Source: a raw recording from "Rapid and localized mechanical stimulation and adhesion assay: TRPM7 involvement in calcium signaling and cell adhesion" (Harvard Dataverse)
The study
The authors vibrate a soft gel beside human umbilical vein endothelial cells (HUVECs) with a glass probe and measure intracellular calcium. One series varies the gel coating; the other compares siRNA against the ion channel TRPM7 with non-targeting siRNA.

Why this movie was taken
It is one of many recordings in the siRNA series, made to compare calcium between the two treatments; it was not selected for what it shows. This field had TRPM7 siRNA 2 days earlier, on fibronectin-coated 20 kPa polyacrylamide at 37 °C. Left: DIC. Right: same field, YPet/ECFP ratio of the Cameleon calcium sensor (higher = more calcium), log scale: blue ≤1.5, cyan 2.0, green 2.7, yellow 3.7, red ≥5. Brightness follows sensor fluorescence; colour in dim areas is unreliable. 40x widefield, about 0.4 µm per pixel (inferred). 54 unevenly spaced frames, 0-1379 s: mostly 30 s apart, about 5-10 s after each stimulus. Stimuli are logged between frames 8 and 9 (210-392 s) and frames 29 and 30 (829-912 s). Imaging was paused while the probe was set near the cell edge, briefly vibrated (about 207 Hz) and lifted, so vibration is not filmed; probe position is not logged. Smoothed, background-subtracted; no bleach or drift correction.

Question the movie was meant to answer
Does the calcium ratio in this cell change after each stimulus, and if so when, where and by how much?

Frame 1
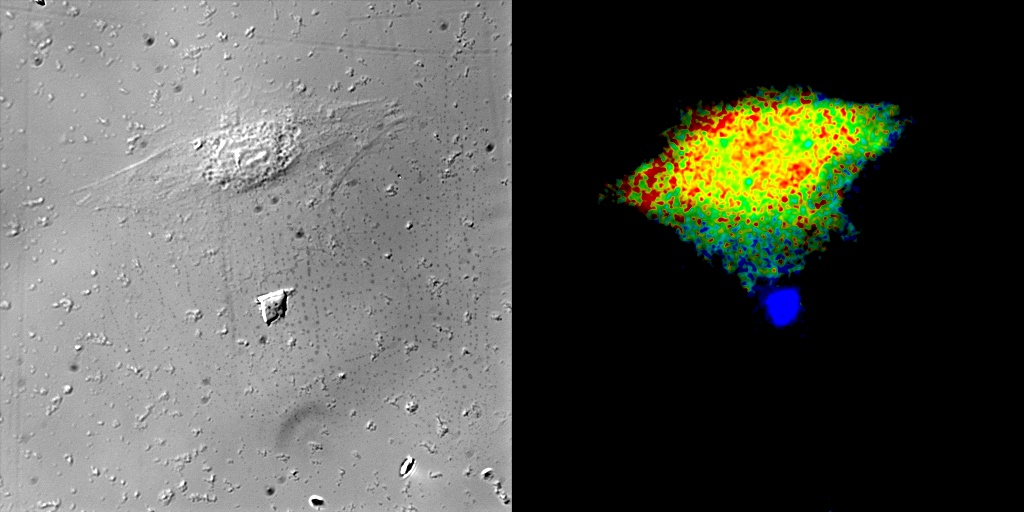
A single endothelial cell is gripping a fibronectin-coated gel through integrins, which link the matrix to contractile actin. In the DIC view, its nucleus sits in a thick, granular centre rich in organelles, and fine linear ridges, probably stress fibres or tensed membrane folds, run out to tapered ends. The sensor also shows a thin lamella spreading from one flank, barely visible in DIC.

Pumps normally hold cytosolic calcium near 100 nM, far below the level outside and in the ER, so opening channels in the plasma membrane or ER can raise it within seconds. TRPM7, a channel-kinase that passes calcium and magnesium and has been linked to mechanical responses, should be reduced here by siRNA, though this movie cannot show by how much. Vibrating the gel will test whether force reaching the cell through its adhesions still raises calcium.

Before stimulation, the cell body reads a ratio of roughly 3 to 4. Without calibration that is this cell's starting point, not proof of raised calcium. The fine mottling is probably noise, and the higher readings along one tapered end and the lower ones in the lamella fall where the cell is thin and dim, so they are weak evidence for calcium gradients. The low-ratio spot beyond the lamella matches a refractile particle, probably autofluorescent debris.

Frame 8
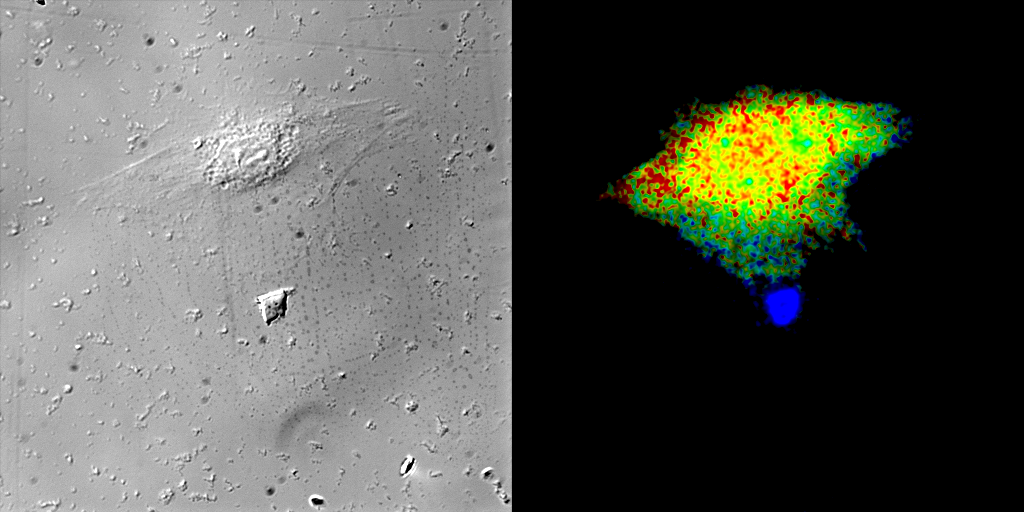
The resting cell does not hold its calcium reading steady. By the log, which puts this frame at 210 s, the cell-body ratio climbs from about 3.7 at the start to 4.1 at 90 s, falls to 3.3 at 150 s and is back near 3.7 at 210 s, and the lamella and tapered ends broadly follow. Influx and ER release drifting out of balance with pumping could produce this. An additive background error should move the dim lamella most, yet it swings no more than the bright cell body, which mildly favours calcium; a focus shift could still move the whole cell at once.

This is a slow swing rather than a spike, but it is large: four other cells in this siRNA series stayed within about 5% before stimulation. It sets the bar, because a response to vibration must exceed an unstimulated range of about 3.3 to 4.1.

The tapered ends and the lamella margin stay nearly in place, so the adhesions that would carry gel motion into the cell appear stable; only a thin process beside the lamella lengthens by a few micrometres.

Small low-ratio spots at the margin of the granular perinuclear zone persist throughout, so that part of the mottling is not noise. They are perhaps autofluorescent or acidic vesicles that skew the sensor ratio rather than pockets of low calcium.

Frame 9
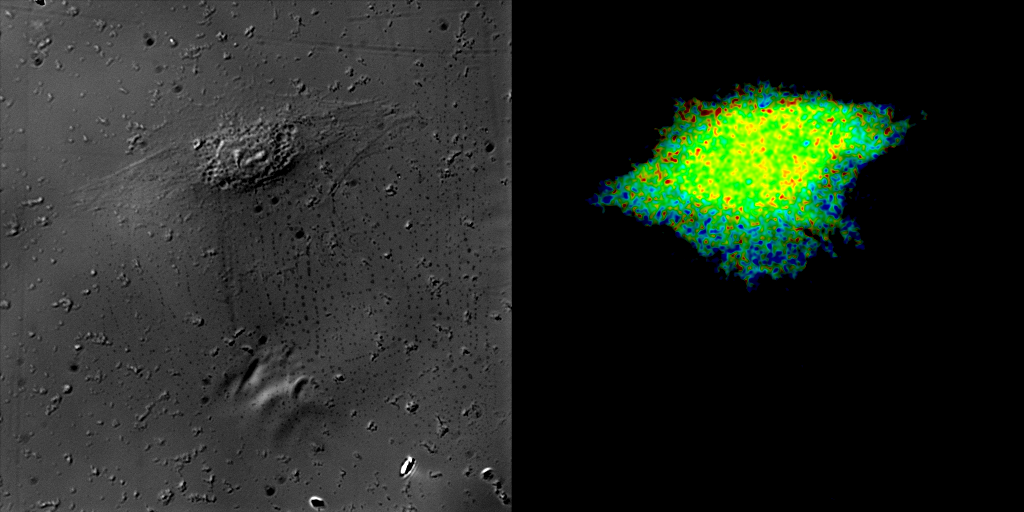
The endothelial cell shows no calcium rise just after its first vibration. By the log, this frame dates from 392 s, 182 s after the previous one and seconds after the stimulus. A crumpled gel patch has appeared beyond the lamella, probably a probe mark, and the refractile particle has vanished from both views, so it was debris.

The cell-body ratio has dropped from about 3.7 to 3.2, with no hot spot on the side of the gel mark. Two non-targeting cells of this series behaved differently: their ratio rose in the first frame, by 26-52% in the third of the cell nearest one edge, and was already falling within 30 s. Here calcium could have fallen through pumping or reduced influx. However, the transmitted light also fell by about 60% during the pause, and the ratio drops more in the dim lamella and one tapered end than in the bright body, so an optical change may explain part or all of it.

That tapered end, which lost the most ratio, now reaches roughly 8-10 µm farther and is blunter, and its marginal ridge is fainter. The end may have spread or relaxed its tension during the pause, although better visibility of the thin edge could exaggerate this. The cell is still spread and attached, so gross detachment does not explain the missing rise. TRPM7 loss might, as might weak force transmission, and a brief transient during the unfilmed vibration remains possible.

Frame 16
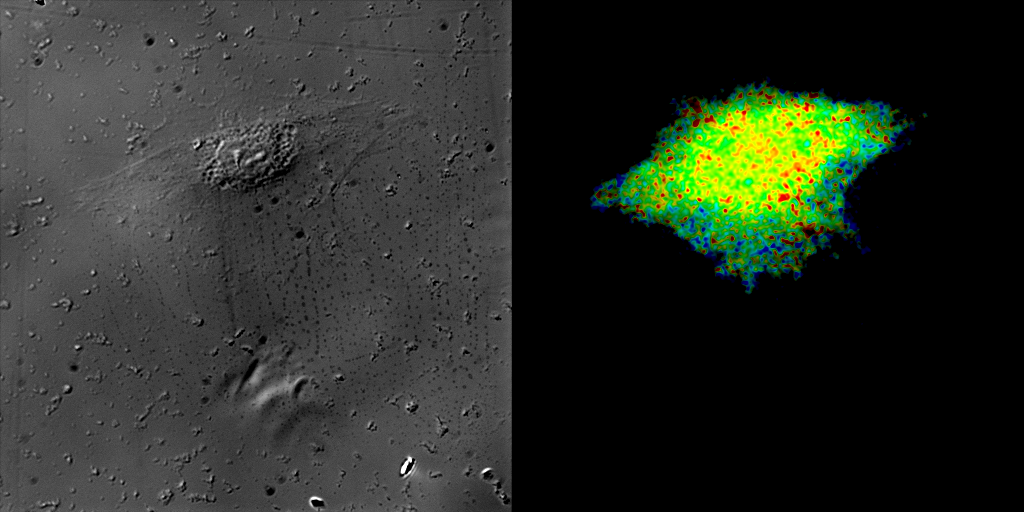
The endothelial cell regains part of its lost calcium reading within a minute of the vibration, without mounting a clear response. By the log, this interval runs only from 392 to 454 s. The cell-body ratio stays at 3.1-3.2 for about 18 s, climbs to about 3.5 by 437 s and ends near 3.4, which is still in the lower part of its prestimulus range. The lamella rises along with it, and no part of the cell leads.

Calcium entering through channels opened directly by force would be expected in the first frame after the pause, near the probe. In untreated HUVECs on vibrated gels, the response depends on external calcium and stretch-activated channels, and ER release then spreads it across the cell (PMC3203865). A uniform climb of about 11% that starts some 20 s late could be a weak ER-dependent response, but unstimulated swings before the vibration were just as large, so slow rebalancing of influx, release and pumping fits equally well. The transmitted light changes little while the ratio climbs, so the light step at the pause does not explain it, though focus or background drift still could.

The cell stays spread and its extended tapered end holds its new position, so its adhesions apparently survived. The missing response cannot be pinned on TRPM7 loss from this cell alone.

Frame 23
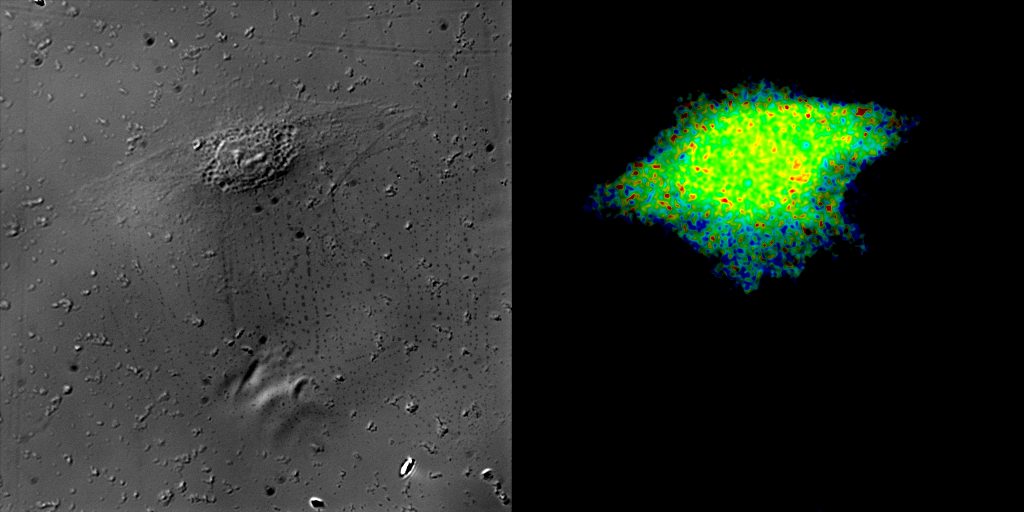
The endothelial cell's calcium reading rises and falls repeatedly in the lower part of its resting range, with no sustained or delayed response. By the log, this interval runs from 454 to 649 s. The cell-body ratio starts near 3.4, dips to 3.3, reaches about 3.5 at 499 s, falls to 3.1 at 559 s, recovers to 3.4 at 619 s and ends near 3.1. The lamella follows these swings, and no wave or focus spreads across the cell.

Influx, ER release and pumping drifting in and out of balance could do this over one to two minutes. A shifting background should disturb the dim lamella most, yet body and lamella move by similar fractions, and contrast in the fine ridges is steady while the ratio swings, so neither background nor a large focus change is an easy explanation. These swings match the size of the climb within a minute of the vibration, which weakens the case that the climb was a response.

The low-ratio perinuclear spots persist, consistent with vesicles, and the outline barely moves, so adhesion looks intact.

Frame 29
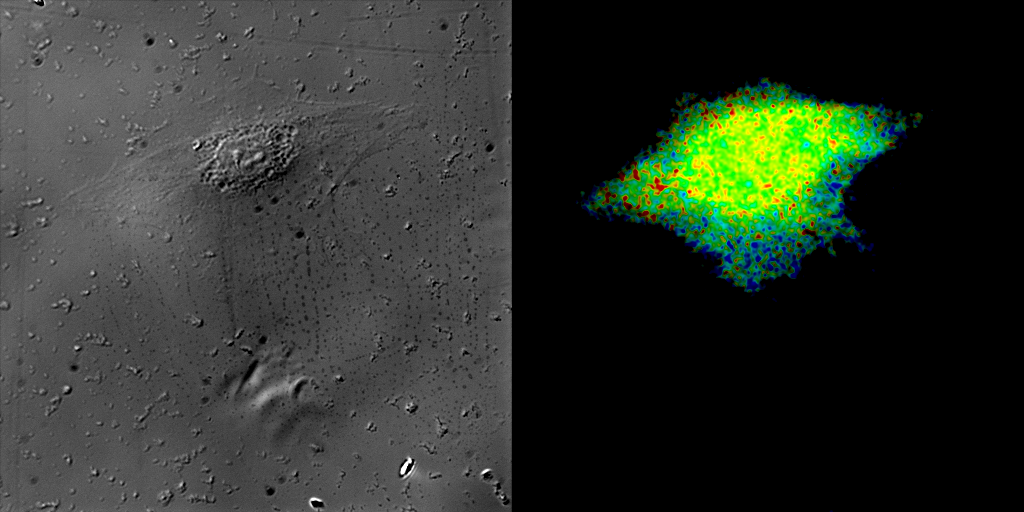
The endothelial cell still wanders at the low end of its calcium range, with no sign of a late response to the first vibration. By the log, this interval runs from 649 to 829 s. The cell-body ratio stays at 3.1-3.2 until 739 s, slips to about 2.9 at 769 s and recovers to about 3.25 at 829 s. The whole cell body shifts together, without a focus or wave, and the high patch in one tapered end in the last frame lies where sensor signal is dim.

The 769 s dip, with no stimulus nearby, goes below the reading just after the first vibration. That weakens the case that the earlier drop and rebound were a response. Pump-leak balance or optical drift could produce either.

The outline changes little, which suggests that adhesion persists. Frame 29, logged at 829 s, is the last baseline before the second stimulus; its reading is already rising, and a response should clearly exceed the unstimulated range of roughly 2.9 to 4.1 seen so far.

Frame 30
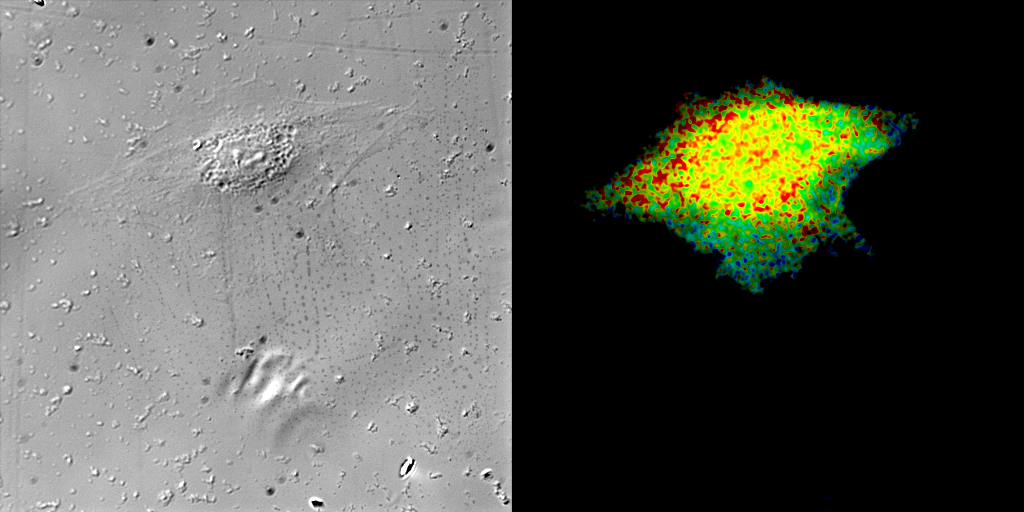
The endothelial cell now reads higher calcium just after the second vibration, but not beyond its own unstimulated range. Frame 30 is logged at 912 s, 83 s after the last one, and the reshaped crumpled gel patch beyond the lamella suggests that the probe touched there again.

The cell-body ratio steps from about 3.25 to 3.7, a rise of 13%, or about 20% over the mean of the last three frames; before any stimulus it had reached 4.1. The lamella rises by about 18% and one tapered end by about 30%. If real, calcium probably entered through residual TRPM7 or other stretch-sensitive channels, perhaps with ER release, since a cell-wide rise is the commonest response of untreated HUVECs to gel vibration (PMC3203865).

However, the rise shows no gradient toward the gel mark, whereas two non-targeting cells of this series rose most at one edge. The transmitted light also jumped back to the level it had before the first pause, when the ratio had dropped. The two steps mirror each other, with the same tapered end changing most each time, so an optical shift could account for much of this one. A decay back to baseline under steady light would favour a transient. The cell stays spread and attached.

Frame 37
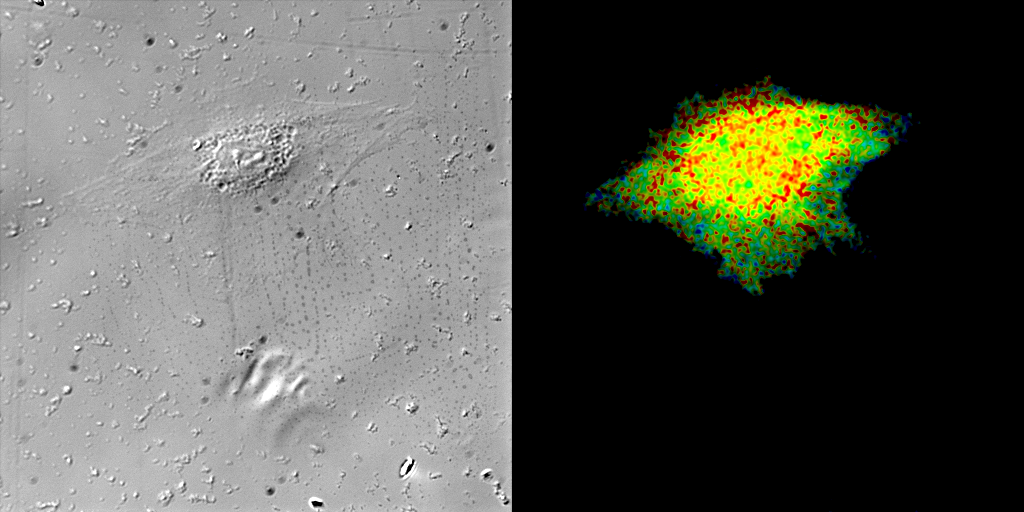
The endothelial cell keeps its calcium reading inside the upper part of its resting range, without the decay expected of a brief, pump-cleared transient. By the log, this interval covers only 47 s, from 912 to 959 s. The cell-body ratio stays at 3.7-3.8 until 931 s, eases to 3.6 at 938-951 s and returns to 3.7 by 959 s, when the lamella also reads somewhat higher. In two non-targeting cells of this series, most of the rise at the most responsive edge had gone within about this time.

A small, sustained influx through residual TRPM7 or other channels, perhaps supported by store-operated entry, could hold such a level. However, an optical offset left by the pause would persist too, and the level lies within unstimulated wander.

The high reading in one tapered end drops abruptly between 931 and 938 s while the cell body barely changes. The signal there is dim and lies at an edge sensitive to channel alignment, so it does not establish localized entry. The low-ratio perinuclear spots persist, consistent with vesicles, and the cell's outline barely changes, which suggests its adhesions still hold.

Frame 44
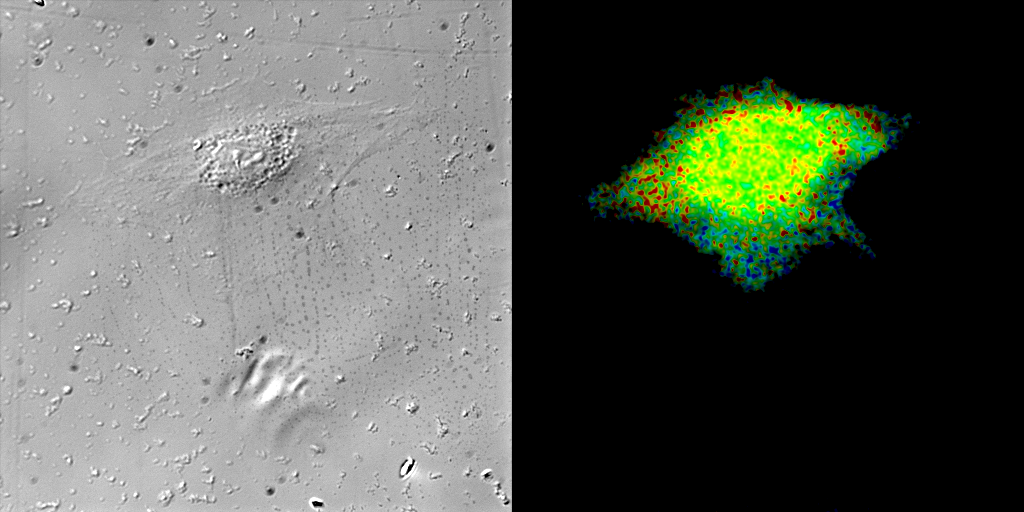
The endothelial cell lowers its calcium reading after holding it for about a minute beyond the second vibration. By the log, this interval runs from 959 to 1079 s. The cell-body ratio edges up to about 3.8 at 966-973 s, only slightly above its first post-stimulus reading, then drops to about 3.4 by 989 s, rebounds slightly at 1019 s and settles near 3.2-3.3 at 1049-1079 s. That is close to the 3.25 read just before the stimulus. Lamella and body fall together, without a wave.

A modest influx, perhaps with ER release, later outpaced by plasma-membrane and ER pumps, would fit a plateau of about a minute followed by a fall over roughly 80 s. The transmitted light stays steady during the fall, so a fixed optical offset left by the pause cannot by itself explain it.

Still, the peak does not exceed the 4.1 reached before any stimulus, the fall is no larger than unstimulated ones, and the first vibration was followed by a drop. I would call this at most a possible weak response; one cell cannot show what TRPM7 loss contributed. The cell stays spread, so adhesion apparently holds.

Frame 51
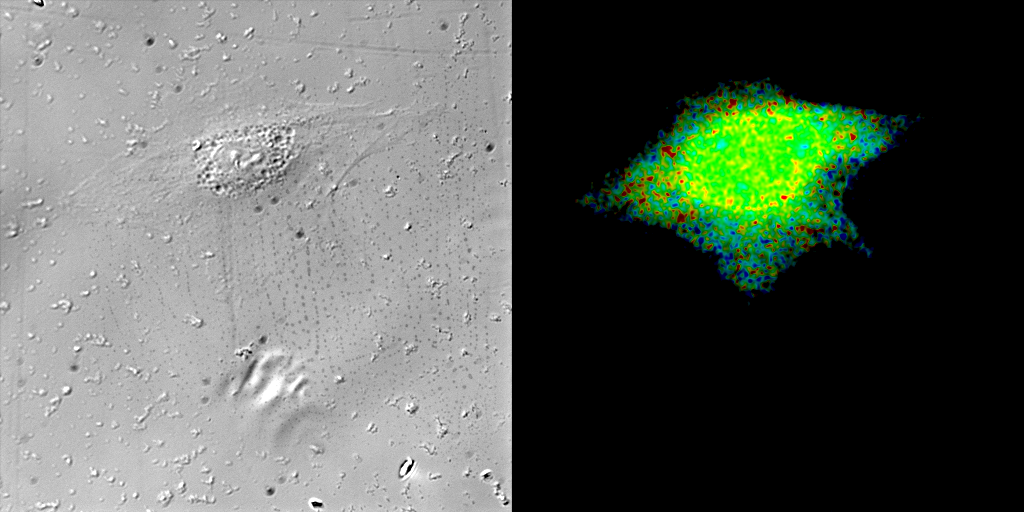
The endothelial cell does not settle; its calcium reading drifts to the low end of its range, with no further response. By the log, this interval runs from 1079 to 1289 s. The cell body ticks up slightly to 3.3 at 1109 s, falls to about 3.0 by 1169 s and stays there through 1289 s. The cell body falls as a whole, without a focus or wave, while the dim lamella falls less and more unevenly.

Calcium pumps that stay active after a rise can push calcium briefly below rest, but with so small a rise that is a guess. Uncorrected bleaching of YPet, the sensor's acceptor, would also lower the ratio, though earlier rebounds show that bleaching is not the only influence. Slow drift of either kind may also account for part of the fall after the second vibration, leaving that response only tentative.

The low-ratio perinuclear spots persist, suggesting that they are structures rather than passing calcium changes. The margin opposite the lamella draws in very slightly beside one tapered end, but the cell stays spread, so its adhesions largely hold.

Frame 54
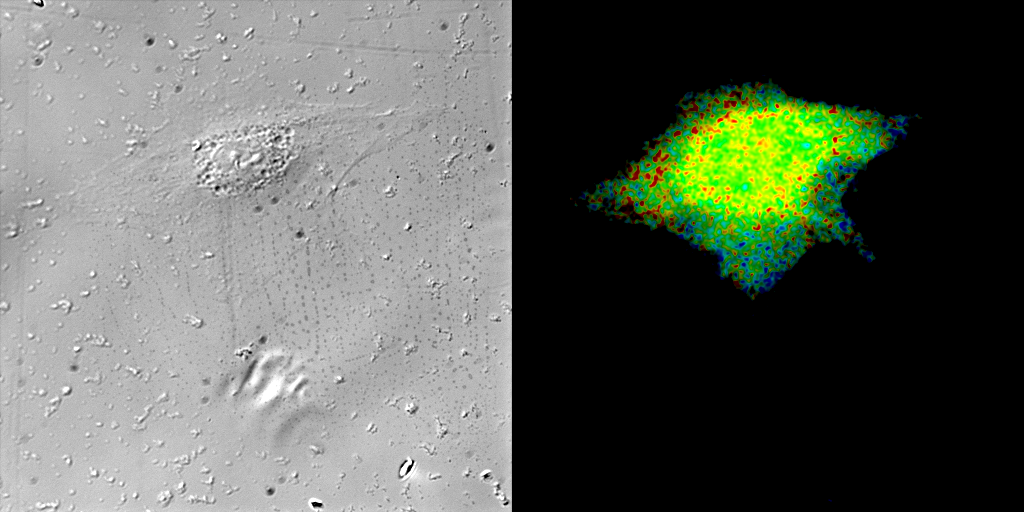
The endothelial cell's calcium reading climbs again without any logged stimulus, so the low level of the last interval was not a new resting state. By the log, the cell body is at 3.0 at 1319 s, 3.2 at 1349 s and about 3.3 at 1379 s. The lamella rises by a similar fraction, with no wave. The brighter patches in one tapered end lie in dim signal and do not locate an entry site.

Slow imbalance between channel leak, ER release and pumping could produce this rise, as could focus or background drift. The reversal shows that bleaching alone cannot explain the preceding fall.

A spontaneous rise of about 9%, against a 13% step between the frames either side of the second vibration, weakens that response further. Overall, the first vibration was followed by a drop and the second by a step that stayed within unstimulated wander, and both steps coincided with changes in transmitted light. The perinuclear low-ratio spots persist and the cell remains spread, so it probably stayed attached throughout. A weak or absent response fits reduced TRPM7, but one cell without measured force delivery leaves the cause open.

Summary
An adherent endothelial cell holds cytosolic calcium low by balancing channel leak and ER release against pumps. Integrin adhesions could carry gel motion to force-sensitive channels, including TRPM7, which should be reduced here. All times below are logged times.

Before stimulation (0-210 s), the cell-body ratio swung between 3.3 and 4.1. After the first pause (392 s), it read 3.2, then climbed to 3.5 by 437 s and wandered between 2.9 and 3.5 until 829 s. After the second pause (912 s), it stepped from 3.25 to 3.7, reached 3.8 at 966-973 s, fell to 3.2-3.3 by 1049-1079 s and about 3.0 by 1169-1319 s, then rose unprompted to 3.3 by 1379 s. Body and lamella generally moved together, without a wave. The cell stayed spread, so adhesion probably persisted, although parts of its edge changed shape.

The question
The movie answers this partly, and shows no convincing response. After the first stimulus the ratio fell from 3.7 to 3.2 (210 and 392 s), then partly recovered. After the second it rose by about 0.4, or 13% (829 and 912 s), and returned to its prestimulus level by 1049-1079 s. This rise was cell-wide, with no gradient toward the gel mark, and never exceeded the range seen before any stimulus. Transmitted light fell by 60% at the first pause and recovered at the second, in the same direction as each ratio step, so optics may explain much of both; the later fall, under steady light, needs another cause. Two non-targeting cells of this series rose most at one edge (26% and 52% in that third) and began decaying within 30 s. Other TRPM7-siRNA cells varied: one rose and two stayed flat. Unfilmed vibration could hide a brief transient, and without measured force TRPM7's contribution cannot be judged.

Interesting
1. Calcium readings wandered slowly across the whole cell without stimuli, by about 20%, while four other cells of the series varied by no more than about 5% before stimulation. Shifting leak and pumping could do this; so could focus drift. The dim lamella swung no more than the bright body, which argues against a simple background offset. Confidence is high in the ratio change, low to moderate in a calcium cause. Compare a calcium-insensitive sensor, inspect YPet and ECFP separately, and repeat with calcium chelated.

2. Small low-ratio spots persisted near the nucleus. They could be acidic or autofluorescent vesicles that distort the sensor reading; genuine low-calcium pockets in cytosol seem unlikely. Confidence is high in persistence, low in identity. Image unlabelled cells and stain lysosomes.

3. One tapered end became blunter and reached roughly 8-10 µm farther across the first pause, and its bright marginal ridge faded afterwards. A thin process beside the lamella lengthened by several micrometres, starting before any stimulus, and the margin opposite the lamella drew in by a few micrometres. Spreading with loss of edge tension, or ordinary edge remodelling, could explain these; changing visibility may exaggerate them. Confidence is moderate in the changes, low in any link to vibration. Label membrane and paxillin, and compare unvibrated cells.

